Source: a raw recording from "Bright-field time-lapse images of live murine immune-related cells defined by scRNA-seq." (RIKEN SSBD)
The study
Single live mouse cells were filmed, then isolated by an automated cell picker and profiled by single-cell RNA sequencing, which gave each cell its type. One set covers three cell lines (T cell, leukemia, hematopoietic progenitor); another covers primary CD4+ T, CD8+ T and B cells from blood.

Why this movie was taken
It is one of many recordings in a collection pairing the live appearance of single cells with a sequencing-defined type; it was not chosen for a particular event. The central cell was typed as the T cell line; the three lines were apparently imaged as a mixture (inferred from the file name). Any other cell in view is of unknown type. Greyscale bright field, Nikon Ti2-E, 20x objective, one focal plane, no label; brightness is optical contrast and depends on focus. 30 frames, 1 min apart, 0 to 29 min. The field is 32 x 32 µm, enlarged 4x (0.08 µm per pixel as shown), with fixed contrast and no frames dropped or averaged. The crop appears re-centred on the cell in each frame, so travel cannot be read and neighbours or debris may shift. No treatment is recorded; medium, temperature and substrate are unknown.

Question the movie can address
What do the outline, surface and visible interior of this cell look like over 29 min, and do they change?

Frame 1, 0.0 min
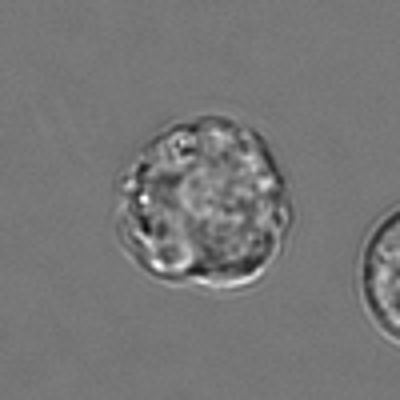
This is a single mouse T-line lymphocyte, about 13 to 14 µm across, larger than a resting blood T cell (usually 6 to 8 µm) and in keeping with a growing, cycling line. In such cells a large nucleus leaves a thin shell of cytoplasm holding mitochondria, vesicles and lipid droplets. Beneath the membrane, an actin-myosin cortex sets the outline: even tension rounds the cell, while local weakening or detachment lets pressure push out blebs, and directed actin assembly builds lamellae and a polarised front. The recording asks how far this surface and interior rearrange over 29 minutes without recorded stimulation, in a cell later typed by its RNA.

At the start the cell is roundish and unpolarised, with no clear leading edge or uropod, but its cortex is uneven. Low, broad lobes meet at shallow indentations along the margin, and thin-rimmed bulges at the lower left and right flanks are probably blebs or folds. Small refractile bodies, probably vesicles or droplets, gather near the periphery, and a rounded vacuole-like profile lies by the lower-left edge. The finer-grained centre may be nucleus, but no envelope is resolved. The lobed surface could reflect ordinary cortical activity or early stress; one frame cannot separate them. A smoother-edged neighbour of unknown type lies apart, without contact.

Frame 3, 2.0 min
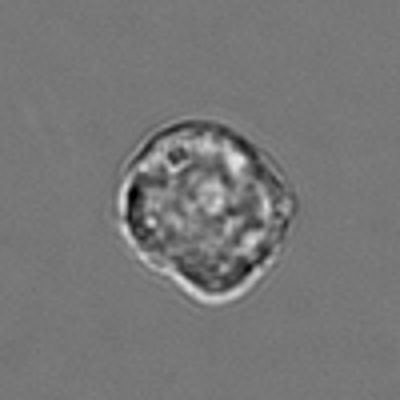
The cell is remodelling its cortex within a minute, pushing out local protrusions and taking them back without settling on a front. By 1 min the left flank has drawn out into a broad point holding granules, while a rounded bulge projects at the lower right. By 2 min both have largely withdrawn, leaving a compact, angular body with a blunt lower corner and a small bump on the right. Bleb growth followed by actin-myosin recovery would fit the rounded bulge; the broader point may owe more to actin assembly. Sampling each minute cannot separate these.

A refractile inclusion, probably the same one, stays near the upper-left margin throughout, which argues against whole-cell rolling as the sole cause. The earlier vacuole-like profile is no longer recognisable, so it may have been a surface fold or has left focus. Overall size is roughly kept, so there is no clear shrinkage to suggest death. The neighbour has left view, but which cell moved is unknown.

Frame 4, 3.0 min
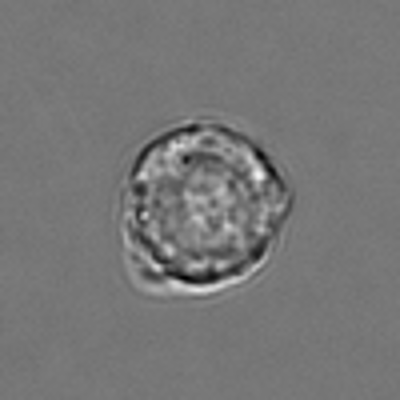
The cell has moved its cortical activity to a new site. The blunt corner seen at 2 min has drawn in, so the body is rounder, and on the flank next to it a thin, low-contrast skirt now extends about 2 µm beyond the dark edge of the body. Granules largely stay behind that edge. This would fit a bleb, where membrane lifts off the cortex and fills with cytosol, but the skirt's faint internal texture and flat appearance fit an actin-built lamella or fold equally well. The small bump on the far side persists as a blunt point, so not every protrusion is recovered within a minute.

Inside, a curved line bounds part of a finer-grained central region, with granules and vesicles outside it. This is probably the nuclear edge, though a small focus shift could have revealed it. The refractile inclusion now appears as a compact dot beside this arc, if it is the same body. The cell still shows no clear front.

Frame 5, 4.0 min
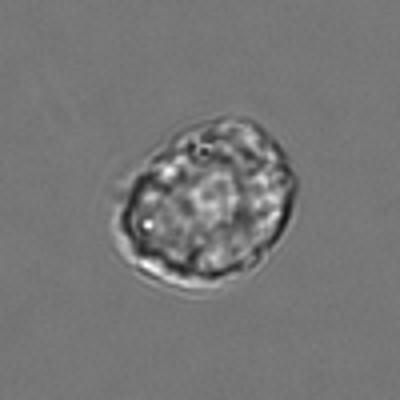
The cell has gone from nearly round to an oval, drawing in the thin skirt while one flank flattens and the upper-right side swells into a broad, granule-filled lobe. Only a narrow bright rim remains where the skirt was, so that protrusion was largely lost within a minute, whether as a recovered bleb or a folded-back lamella. Uneven cortical contraction could squeeze cytoplasm toward a softer region, which would fit the lobe's faint, irregular margin, but tilting of the cell could also alter the profile.

The dark inclusion beside the probable nuclear arc has shifted by about 1.5 µm, while a bright granule near the left edge has moved little and not in the same rotational sense. Simple in-plane turning therefore does not explain the change. Granular cytoplasm is now broader on the lobe side of the arc, so the interior looks asymmetric. This might precede polarisation, but one frame does not establish a front.

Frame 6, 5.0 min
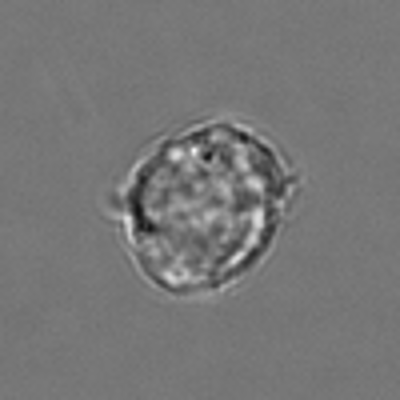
The cell has reversed its asymmetry and rounded up again: the broad upper-right lobe has drawn in behind a smoother, darker margin, while granular cytoplasm now fills a shallow bulge on the lower-left side, where the skirt had been. The dark cortical edge on the left ends in an inward hook at the start of this bulge, as if the cortex there gave way or was rebuilt further out. Contraction on one side pushing cytoplasm toward a weaker region would fit, as would a tilt of the cell. Either way, the lobe was short-lived, which weakens the suggestion that it preceded polarisation.

A spike about 1 µm long now projects from the right flank, near the earlier blunt point, and fainter material sits outside the left flank. These may be small actin-rich projections or membrane tethers, though adherent debris is possible. The dark inclusion stays near the top, but the bright granule at the left edge is no longer visible there and the probable nuclear arc is unclear, so out-of-plane motion or a focus change probably contributes.

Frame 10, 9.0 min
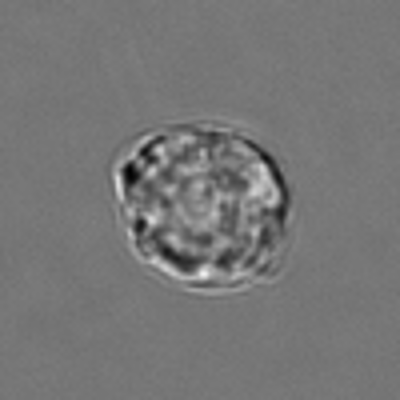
The cell produced its largest deformation so far and reversed it within about a minute. At 6 min very faint domes stood out from opposite flanks of a compact body. By 7 min granular lobes occupied both flanks, stretching the cell to about 18 µm, with a clear, thin-walled bubble 3 to 4 µm wide beside one of them. By 8 min it was nearly round again, about 13 µm across.

The clear bubble strengthens the case for blebbing: cytosol probably lifts membrane where the cortex weakens or detaches, then actin-myosin rebuilds beneath it and retracts it. The granular lobes may be older blebs that organelles have entered, although actin-driven spreading could contribute. Opposed lobes can accompany division, but no furrow appears and the cell recovers one body.

At 9 min the left margin is angular again and a small fold or bleb sits at the lower right, so activity continues. Repeated recovery without lasting shrinkage or fragmentation argues against advanced apoptosis, though not against stress.

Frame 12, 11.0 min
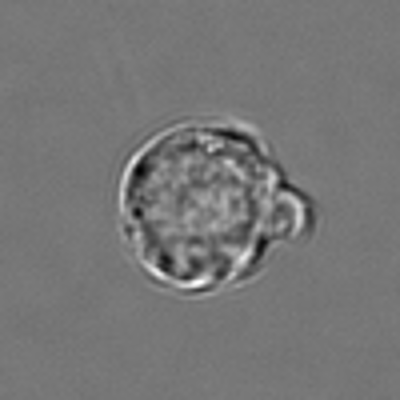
The cell now keeps a protrusion on one flank for at least a minute, longer than most earlier ones, but reshapes it. By 10 min the body is angular and the right flank, near the fold seen at 9 min, tapers into a point about 3 µm long containing refractile material. By 11 min the body has rounded again, while the point has become a blunt knob about 4 µm wide, set off by a notch on each side.

Local contraction or a stiffer cortical collar around a softer patch could produce this bleb-like knob; its internal texture suggests that more than clear fluid has entered. The tapered stage also fits actin-driven extension or a brief attachment. A uropod, the rear knob of a migrating T cell, is possible, but no opposing front is visible.

Of two dark inclusions along the opposite margin, the upper moves under 1 µm between 10 and 11 min and the lower about 2 µm, closing the gap between them from about 5 to 3.4 µm. Unequal movement fits local deformation as the body rounds up, with at most slight whole-cell turning. The broad, fine-grained centre is probably nucleus, and the small knob does not resemble a dividing daughter.

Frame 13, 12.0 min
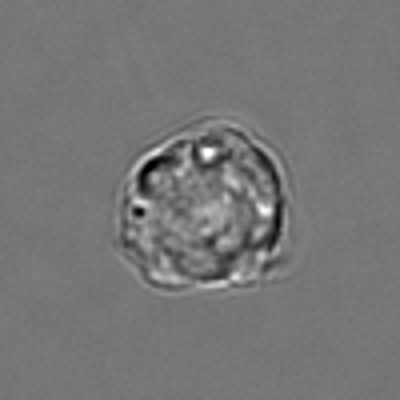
The cell has taken back its knob within a minute, so this protrusion, first seen as a point at 10 min, lasted between one and three minutes in all. A smooth, dark margin now runs unbroken across its former base, with a bright granule just inside. Withdrawal at this speed fits a bleb whose membrane regained an actin-myosin cortex and was pulled in; in other cells blebs grow over tens of seconds before that cortex re-forms and retracts them (PMC9337749). It weakens the uropod idea. The knob could instead have tilted out of focus, although the dark inclusion on the opposite flank has barely moved.

Cortical activity has shifted again: the body is angular, about 13 to 14 µm across, with a blunt peak at the top, a flattened base and a thin wisp at the lower right, perhaps a fold or retraction remnant. On the left, the dark edge stops near the inclusion and gives way to a fainter, shallow bulge, much as at 5 min. Granules ring the finer-grained, probably nuclear, centre; their sharper contrast may partly reflect focus. No lasting front has formed.

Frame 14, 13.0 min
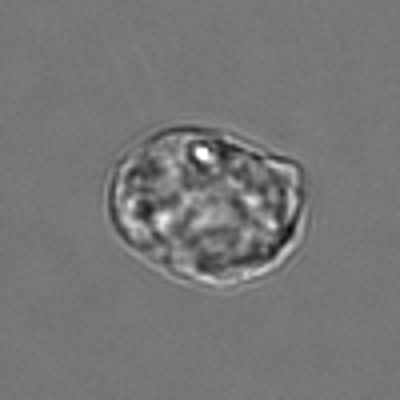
The cell has stretched into an oval, pushing out both flanks while its peak flattens, and it now measures about 15 to 16 by 12 to 13 µm. On the left, the shallow bulge has grown into a broad, smooth lobe. The dark cortical edge that ended there has gone, and granules fill the space, so cytoplasm has probably flowed in behind a yielding cortex. A dark, blurrier body, probably the earlier inclusion, lies near its old place but about twice as far from the margin, which favours outward expansion over sideways transport.

On the opposite side, the upper flank has straightened and ends in a blunt corner with a clear strip beneath its edge, perhaps a small bleb or fold. The bright granule near the top has barely moved, which argues against large in-plane turning. Flattening or tilt could contribute to the new outline, and the coarser interior, with the nuclear region harder to trace, may partly reflect focus. Opposed bulging recalls 7 min; again there is no furrow.

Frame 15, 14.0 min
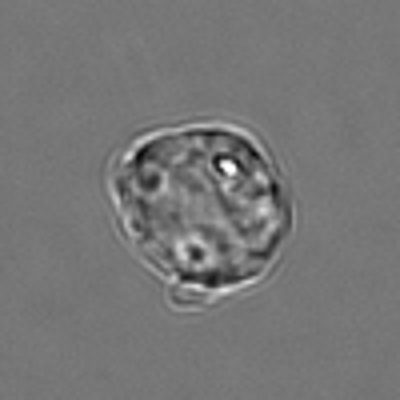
The cell has pulled in its flanks and rounded up from the oval, while pushing out a fresh protrusion at its base: a clear, thin-walled pocket about 3 to 4 µm wide and nearly 2 µm deep. The dark body edge continues across the pocket's base and granules stay behind it, so this is probably a young bleb, with cytosol lifting membrane off a cortex left in place. Cortical contraction could drive both changes, although a thin membrane fold remains possible.

Inside, a smoother region now lies off-centre, bounded by an oblique line with granular cytoplasm crowded beyond it. This is probably the nucleus, seen more clearly than at 13 min. The bright granule has moved about 2.4 µm clockwise, so partial turning may contribute to the new outline. The dark inclusions cannot be matched securely, and a ringed body near the base is newly distinct, so tilt or refocusing probably adds to the rearrangement. The opposed bulging again resolved without a furrow.

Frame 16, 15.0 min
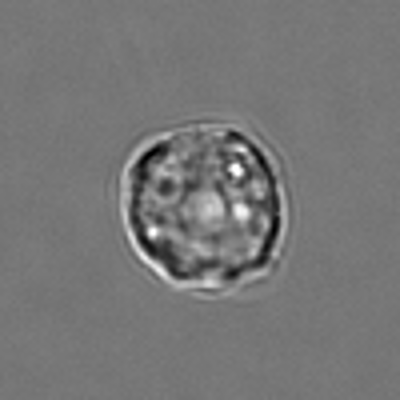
The cell has taken back the basal pocket within a minute and drawn its left flank inward, changing from a broad, angular profile to a nearly round one about 13 to 14 µm across. The pocket's rapid loss supports the bleb reading, with actin-myosin probably rebuilt under the membrane and pulling it in, though a fold could flatten as quickly. A ringed dark inclusion on the left has moved inward by about 1.5 µm along with that flank, while the bright granule has shifted less than 1 µm, so local contraction fits better than whole-cell turning.

The cortex is not uniformly settled. The dark body edge is interrupted at the top and base, and a shallow, thin-rimmed bulge at the basal gap may be a bleb remnant or a new one.

The smooth nuclear area and its oblique boundary are less distinct. A paler, rounded patch about 3 µm wide now lies centrally, perhaps part of the nucleus or a vacuole. The basal ringed body has faded and other granules have brightened, so refocusing or tilt probably contributes.

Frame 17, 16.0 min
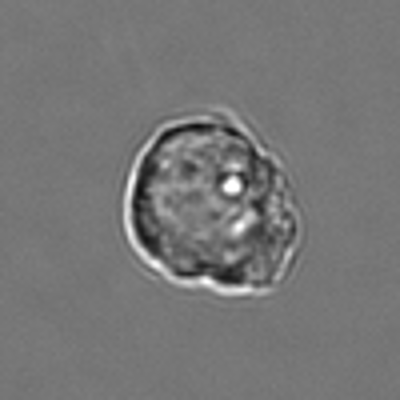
The cell has opened a broad protrusion along its right flank while closing the gap in its upper margin. In place of the dark edge, an irregular, finely granular lobe now extends about 3 µm beyond a broken dark arc, which is probably the remodelled body edge. The opposite side remains smooth, so contraction there could be driving cytoplasm toward a weaker flank. Granules in the lobe, unlike the clear basal pocket at 14 min, suggest either an older bleb that cytoplasm has entered or a ruffled, actin-built lamella. A small clear cap at the upper right could be a separate bleb.

The two bright bodies near this flank have shifted about 1 µm toward the base, and a dark inclusion, if correctly matched, has moved up and inward. These moves share a clockwise sense but differ in angle, so partial turning probably accompanies deformation. The pale central patch has gone, making a stable vacuole less likely, although refocusing could hide one. One frame of asymmetry still does not establish a migratory front.

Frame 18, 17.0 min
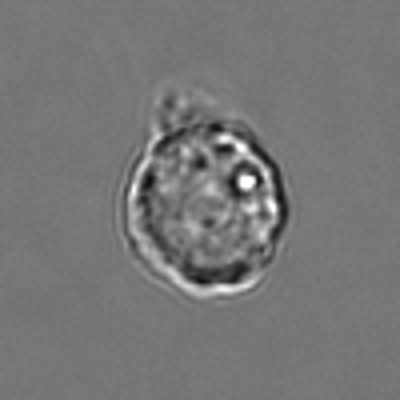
The cell has drawn in its right-flank lobe within a minute and opened a new protrusion at its upper margin. A continuous dark edge now rounds the right flank, while a faint cap about 6 µm wide and 3 µm high rises from the top, with a textured knob on its left side and a paler dome beside it. The darker body edge still runs beneath the cap, so blebbing is plausible: contraction may have driven cytosol under membrane lifted from the cortex. The textured part could instead be a ruffle or an older bleb that organelles have entered.

The bright granule and the upper dark inclusion moved only about 1 µm, both mainly rightward, so in-plane turning did not carry the old lobe to the top. The right edge's reversed contrast and the cap's blur suggest tilt or a height difference, which may exaggerate both changes. A ringed central area with a dark dot could be nuclear detail, but its identity is unresolved. The short-lived lobe again argues against a stable migratory front.

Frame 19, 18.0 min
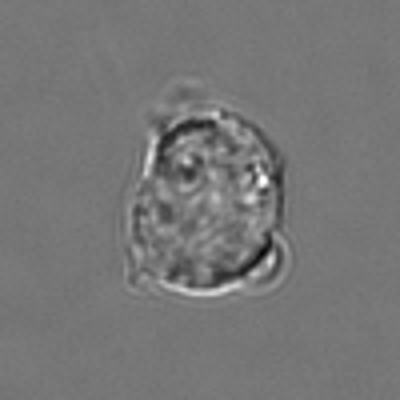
The cell has opened a second protrusion while only partly recovering the first. At the lower right, a clear, thin-walled pocket about 4 to 5 µm wide and 2 µm deep stands outside a dark, unbroken body edge, with no granules in it. As with the basal pocket at 14 min, this is probably a young bleb: pressure lifts membrane off the cortex and cytosol fills the gap. The upper cap remains as a fainter dome that has lost its textured knob, perhaps because the cortex is rebuilding there, though defocus could hide the texture.

The left flank has also changed, straightening above and losing its dark edge below, where granular cytoplasm reaches a thin, angular corner. Contraction above could be driving cytoplasm into this weaker region. Activity at three separate sites fits unpolarised blebbing better than migration.

The bright granule has dimmed and appears broken up after moving only about 1 µm, so refocusing or tilt contributes. The central ringed area is no longer recognisable, leaving its nuclear identity unsupported.

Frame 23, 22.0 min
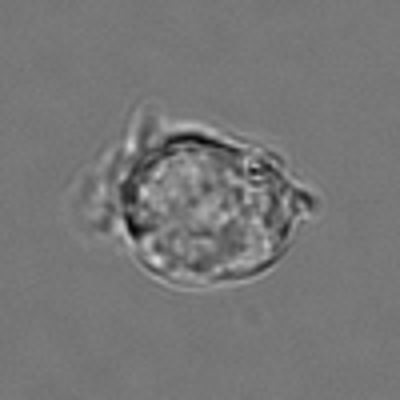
The cell has formed its most persistent asymmetry yet, which may be early polarisation. By 19 min it had taken back the clear lower-right pocket, as expected of a bleb, while the top, where the cap stood, had become a dark-edged hood set off by notches. At 20 min it was oval, about 17 by 12 µm, with a faint veil beyond its upper-left end. By 21 min the veil had broadened into folded, ruffle-like sheets reaching round to the left, while blunt corners stood out at the right and base. At 22 min the body is shorter again, with a finger and textured tuft left on the veil side and the right corner drawn into a point about 2 µm long.

The folds and persistence fit actin-built lamellae better than simple blebs, and the opposing point could be a uropod or retraction tail. This weakens my 18 min preference for unpolarised blebbing, although travel cannot be read. Yet the long axis swung by roughly 80° from 20 to 22 min while the refractile granule moved only 1 to 1.5 µm per minute, first one way and then back, so the cell has probably rebuilt its extension at new sites rather than turned as a whole. A ringed body about 2 µm across lies on the veil side at 20 and 21 min but is not seen at 22 min; this and the granule's bright-to-dark reversal suggest height changes.

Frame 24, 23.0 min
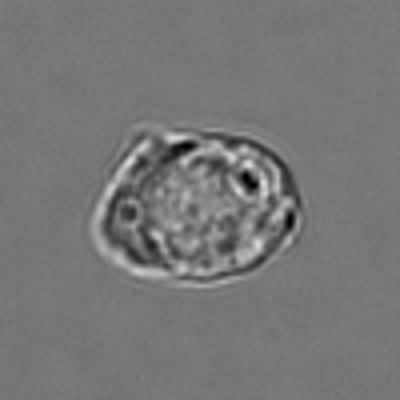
The cell has turned its ragged veil into one broad lobe while pulling in the point opposite, so the asymmetry persists in a new form. The finger and textured tuft are gone as separate projections. In their place a smooth, continuous margin, with a blunt corner near the finger's former base, extends 3 to 4 µm beyond a curved inner boundary that is probably the older body edge. Ruffles may have spread and merged into a lamella, or cytoplasm may have filled a bleb-like bulge. The lobe lies where the tuft was, which favours early polarisation, but the extension stood mainly at the top three minutes earlier and the point was lost quickly, so neither a front nor a uropod looks fixed.

A ringed body about 2 µm wide now lies inside the lobe. A similar body lay on this side at 20 min, before the folded sheets opened, so an older vesicle or droplet is more likely than fluid newly trapped as ruffles folded back (macropinocytosis). It also exceeds the 0.2 to 1 µm cited for macropinosomes in a study of mouse T cells (PMC6954116), though defocus can enlarge such rings, and the match is unproven because none was seen at 22 min. The refractile granule moved only about 1 µm and looks larger and darker, so refocusing or tilt contributes to the clearer interior, including the rounded, fine-grained, probably nuclear region.

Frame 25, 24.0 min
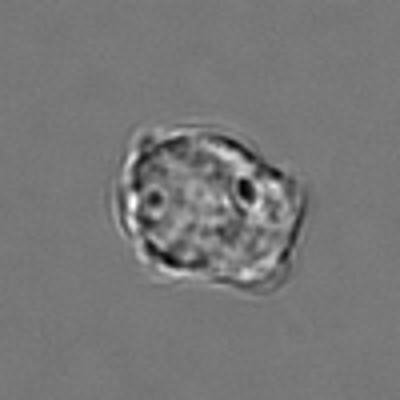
The cell has pulled in its broad left lobe, shortening from about 16 to 15 µm along its former long axis and weakening the case for early polarisation. The ringed body moved inward by about 2 µm with the retreating margin while the refractile granule shifted about 1 µm, so the two drew closer by about 2.5 µm. That pattern fits local contraction better than whole-cell turning. The body's survival makes a real inclusion, perhaps a vesicle or droplet, more likely than a passing fold. A small knob remains at the lobe's upper corner, with a faint rim along the left flank.

The opposite flank now bulges as a broad, granular lobe between shallow indentations above and below, and a thin, clear crescent at its lower corner is probably a young bleb. Contraction on the left may have pushed cytoplasm there; with that corner pushed out, the longest span now runs diagonally, at about 15.5 µm. The indentations are too shallow and uneven to suggest a cleavage furrow. The probable nuclear boundary is less distinct, so tilt or refocusing may contribute.

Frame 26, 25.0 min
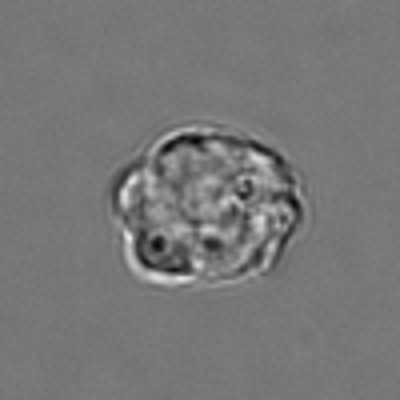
The cell has divided its left flank into two smaller lobes while smoothing over the shoulder above its right-hand lobe, so cortical activity is again dispersed. The upper-left knob is gone; below its site, a shallow bulge about 2 µm deep sits between two notches, with a rounded, dark-edged lobe at the lower left. Uneven actin-myosin tension could produce this, with cytoplasm bulging between stiffer strips, though overlapping folds are possible. The notches are local and do not form a furrow.

A ringed body now lies in the lower-left lobe. If it is the earlier inclusion, it moved about 3.5 µm toward the base while the refractile granule opposite stayed almost in place, which argues against simple in-plane turning. That granule has lost its solid dark core and another dark body has appeared near the base, so tilt or refocusing probably contributes.

The clear crescent at the lower right has gone, as expected of a short-lived bleb, but a narrow flap now lies outside a curved inner boundary there. No lasting front has emerged.

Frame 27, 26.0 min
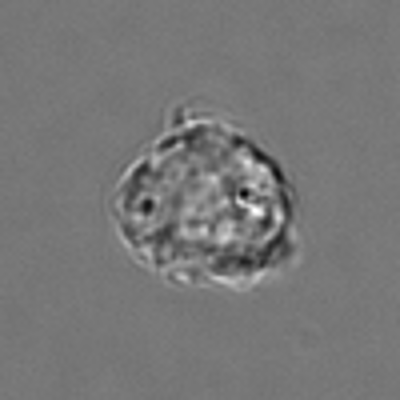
The cell has merged its two left-flank lobes into one blunt corner and drawn in its right-hand lobe, becoming more compact, about 14 by 13.5 µm. A smooth, dark edge now runs along much of the right flank, consistent with cortical tension being restored there. Activity has moved to the margin's other sides: two shallow, thin-rimmed pockets line the base and are probably small blebs or folds, while a spike about 1 µm long rises at the upper left, perhaps an actin-rich projection, a membrane tether or debris.

The left dark inclusion, if correctly matched, has moved about 3 µm back up, nearly reversing its last shift, while the refractile granule opposite moved less than 0.5 µm. Cytoplasm carried with the reshaping flank would explain this better than in-plane rotation. The granule is again compact and dark, and the basal dark body has gone, so tilt or refocusing still contributes. The narrow lower-right flap persists only as a blurred patch, and no front has formed.

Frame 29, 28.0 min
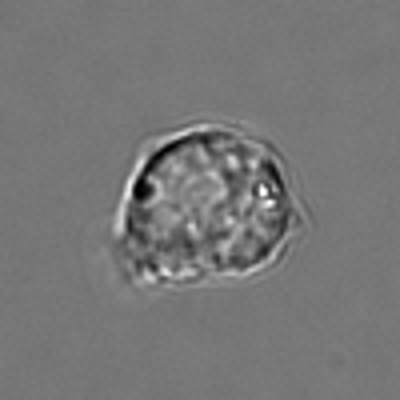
The cell briefly regained a smoother cortex, then reopened it at the lower left. By 27 min the spike and basal pockets had gone and a strong dark edge spanned most of the top and right, consistent with restored cortical tension. A faint, clear skirt about 2 µm wide already stood outside the lower-left body edge. By 28 min that edge has broken down and granules reach a ragged margin there, with a fainter veil beyond. This sequence supports the idea that granular lobes can be older blebs entered by organelles as the cortex beneath gives way, although a ruffle or tilt could look similar.

Meanwhile the upper-left flank has tightened into a smooth arc, and a thin, clear, pointed flap extends about 2 µm from the right flank, perhaps a new bleb or membrane fold. The left dark inclusion, if the same, now abuts the cortex and looks larger, while the opposite granule has turned bright, so height changes contribute. A faint central ring about 3 µm wide is visible, but its nuclear identity remains uncertain. No furrow or lasting front appears.

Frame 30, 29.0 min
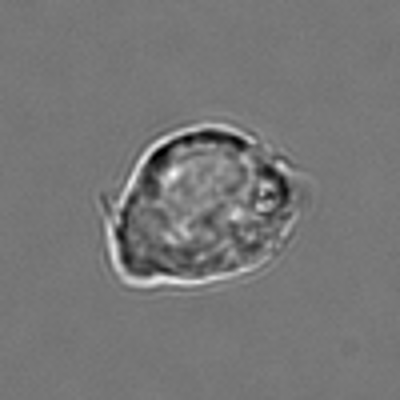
The cell has closed its ragged lower-left margin by rebuilding an edge further out rather than pulling the lobe in. A smooth, continuous rim with dark cytoplasm behind it now wraps a blunt corner there, while the outer veil has gone. This fits a bleb regaining an actin-myosin cortex while still expanded, although a lamella settling into focus could look similar. A spike about 2 µm long at the left flank may be a leftover fold.

Activity has moved to the opposite end: the dark edge breaks at the upper right, where a granular bulge and faint veil extend outward, perhaps as pressure finds a weaker site. The refractile granule there has barely moved, which argues against large turning. A smooth oval about 7 µm long, bounded by an arc, is probably nucleus; the compact left inclusion is no longer distinct, so focus may contribute.

Across 29 minutes the cell repeatedly reshapes and recovers, without a lasting front, division or visible death. Whether this is normal for the line or a stress response remains open.

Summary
This T-line lymphocyte continually remodels its surface. Beneath the membrane, an actin-myosin cortex probably sets the shape: where it weakens or detaches, pressure pushes out a bleb, and a rebuilt cortex pulls it back. Actin assembly may add ruffles and lamellae.

The cell began roundish, lobed and 13 to 14 µm across. From 1 to 5 min, protrusions and lobes changed sites. At 7 min opposed lobes stretched it to about 18 µm, yet it was nearly round by 8 min. A knob lasted from about 10 to 11 min and was gone at 12. Clear pockets, probably young blebs, appeared at 14 and 18 min, each gone a minute later. From 17 min the top was extended, as a cap and then a hood; from 20 to 23 min the extension spread as ruffle-like folds and ended as a broad lobe on the left, which might have been early polarisation, but the lobe shrank by 24 min. At 28 min a granular lobe had a ragged edge; by 29 min a smooth rim enclosed it while the opposite end opened. The cell did not visibly divide or die.

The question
The movie answers this partly. The outline clearly changes: the cell alternates between near-round (8, 15 min), oval (7, 20, 23 min) and angular (9, 29 min), without lasting shrinkage. Its surface switches between smooth, dark-edged stretches and pockets, lobes, folds or spikes, often within a minute. Inside, refractile granules and ringed bodies surround a finer-grained region, probably the nucleus, seen best at 23 and 29 min. Between 12 and 17 min the bright granule shifted clockwise by about 60°, and a dark inclusion, if correctly matched, by about 85°, so the interior or whole cell probably turned partly.

Interior changes are less certain, because tilt or refocusing can alter granule contrast and hide boundaries. One unlabelled focal plane cannot identify organelles or separate blebs from lamellae, and re-centring hides migration. One cell cannot show what is typical of the line, although one of three other T-line cells checked in the collection also made clear pockets that vanished within a minute.

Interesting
1. Clear pockets stay granule-free outside a dark body edge (14, 18 min), whereas other lobes contain granules (16, 28 min). These could be successive bleb stages, with organelles entering once the old cortex gives way. Confidence is moderate for blebbing and low for the sequence. Membrane and F-actin reporters filmed every few seconds, with and without myosin inhibition, could test it.

2. The cell kept part of its margin extended from 17 to 23 min, but the extended region moved roughly a quarter turn, from top to left, while the refractile granule, followed from 20 min, shifted only 1 to 1.5 µm per minute; the asymmetry was then lost. This may be a failed attempt to polarise, perhaps for lack of adhesion or a directional cue, or protrusion spreading along the cortex. Confidence is low. Uncropped tracking on ICAM-1 with and without chemokine, with actin and uropod markers, would test it.

3. A ringed body moved inward with the retreating lobe (23 to 24 min). A similar one was already present at 20 min, before the folds of 21 to 22 min, so an older vesicle or droplet is more likely than a macropinosome formed by those folds. Confidence that it is a real inclusion is moderate; that it is the same body throughout is low, because it was not seen at 22 min. Fluorescent dextran uptake, a lipid dye and z-stacks would distinguish these.

